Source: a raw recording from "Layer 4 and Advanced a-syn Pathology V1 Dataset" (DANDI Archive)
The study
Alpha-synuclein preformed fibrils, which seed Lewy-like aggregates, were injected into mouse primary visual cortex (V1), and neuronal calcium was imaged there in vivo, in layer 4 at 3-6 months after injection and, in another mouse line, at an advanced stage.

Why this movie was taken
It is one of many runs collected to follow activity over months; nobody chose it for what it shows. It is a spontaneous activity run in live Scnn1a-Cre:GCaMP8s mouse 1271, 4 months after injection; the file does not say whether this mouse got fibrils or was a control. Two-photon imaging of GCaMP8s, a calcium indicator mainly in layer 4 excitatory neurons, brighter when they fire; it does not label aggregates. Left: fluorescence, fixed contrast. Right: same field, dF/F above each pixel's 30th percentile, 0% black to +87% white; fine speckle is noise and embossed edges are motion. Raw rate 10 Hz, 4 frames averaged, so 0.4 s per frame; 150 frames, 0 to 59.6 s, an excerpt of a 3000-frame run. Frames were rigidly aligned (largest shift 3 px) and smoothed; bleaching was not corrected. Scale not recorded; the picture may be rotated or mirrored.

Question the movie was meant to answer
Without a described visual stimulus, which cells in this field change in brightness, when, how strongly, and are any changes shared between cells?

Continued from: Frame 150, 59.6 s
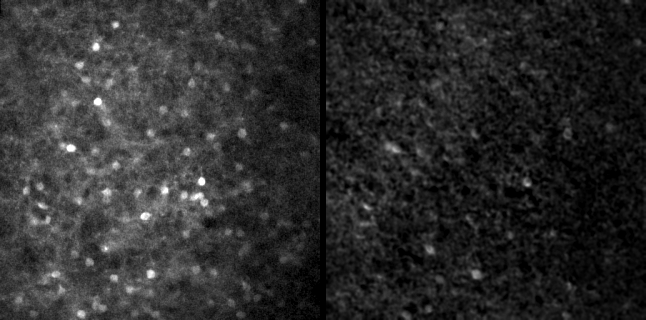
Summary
Layer 4 excitatory neurons normally receive thalamic input and excite one another. Their spikes admit calcium, which GCaMP8s reports. In this minute of spontaneous activity most cells stayed near baseline while small sets fired. The topmost soma was active at the start. An upper neuron followed (1.6-6 s), then two neurons near and above the central cluster (8-19 s). A cluster neuron fired at 20 s and, after a quiet moment at 21.2 s, again at 22 s. The upper neuron fired again at 24-28 s, its neighbour above from 28 to about 40 s, and the topmost most strongly from 45.6 to 54 s. A lower-edge neuron stayed high from about 33 to 43 s. These long elevations probably reflect repeated spiking, whereas brief signals elsewhere fit short bursts. From about 29 to 40 s many more cells took part, in group rises near 31, 34 and 37.6 s, each with brighter neuropil. Neuropil then collapsed near 36, 40, 44, 50 and 54 s, which a few strong cells outlasted. By 59.6 s the topmost soma was only weakly raised and a lower soma was fading after a probable burst.

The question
Largely answered for which cells and when, partly for sharing. The strongest changes are the topmost soma (0 s, about 46-53 s, and +60-70% near 35, 38 and 41.6 s), the upper neuron (2.8 s, 26-28 s), the one between them (28-40 s), the left-edge neuron (33-39 s) and the lower-edge neuron (33-43 s). Several reach the top of the scale (at least +87%), so their true peaks are hidden. Some changes are shared: about 11 cells were active on average at 29-40 s against about 4 otherwise, and cells co-varied more than time-shifted traces allow even after local haze was subtracted, though weakly (mean correlation about 0.07). Two adjacent corner neurons rose together at 33-35 and 52 s. The frame at 34.4 s shows the group rise, 21.2 s near-silence and 36.4 s the few cells outlasting the haze. What drives the sharing is not recorded. The excerpt cannot show any effect of alpha-synuclein; in somatosensory layer 2/3, fibrils injected in the striatum raised spontaneous activity and synchrony nine months later (PMC8643497).

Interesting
1. A few neurons stay active for 8-12 s while most are quiet. This could be normal state-dependent firing or raised excitability. Elevations of 11-14 s also occur in three other spontaneous runs, two from other mice, so they are not peculiar to this field; those mice's treatment is also unknown. I am confident of the long elevations, but not of their cause. Targeted recordings could separate sustained spiking from slow calcium clearance; event durations could be compared between fibril and control mice.

2. Neighbouring upper somata reach their longest maxima at different times from 24 to 54 s. The upward order is not a rule: the topmost fired first at 0 s, the lowest next, and the topmost was also moderately raised while the middle one was at maximum. Different inputs, local inhibition or chance could explain this. Testing the order across all 3000 frames against time-shifted data would help; if it recurs, silencing interneurons could test inhibition.

3. Neuropil brightness swings by roughly 25% within seconds, starting slightly earlier or rising more in the lower half near 42 s and the upper half near 56.8 s, with no consistent lead over the minute. In the large swings near 37 and 49 s nearly every soma brightened and almost none dimmed, which favours a common signal over a change of focal plane, though movement clearly contributes at about 4.4, 27, 51 and 53 s. In layer 2/3 of V1, neuropil fluctuations are likewise coherent over at least 200 micrometres, more so than those of cells (PMC5519560). Arousal or locomotion could contribute, although in darkness locomotion affects only a minority of layer 2/3 excitatory cells, with layer 4 similar (PMC5030095). Pupil and running records, with a calcium-insensitive structural marker, would test this.

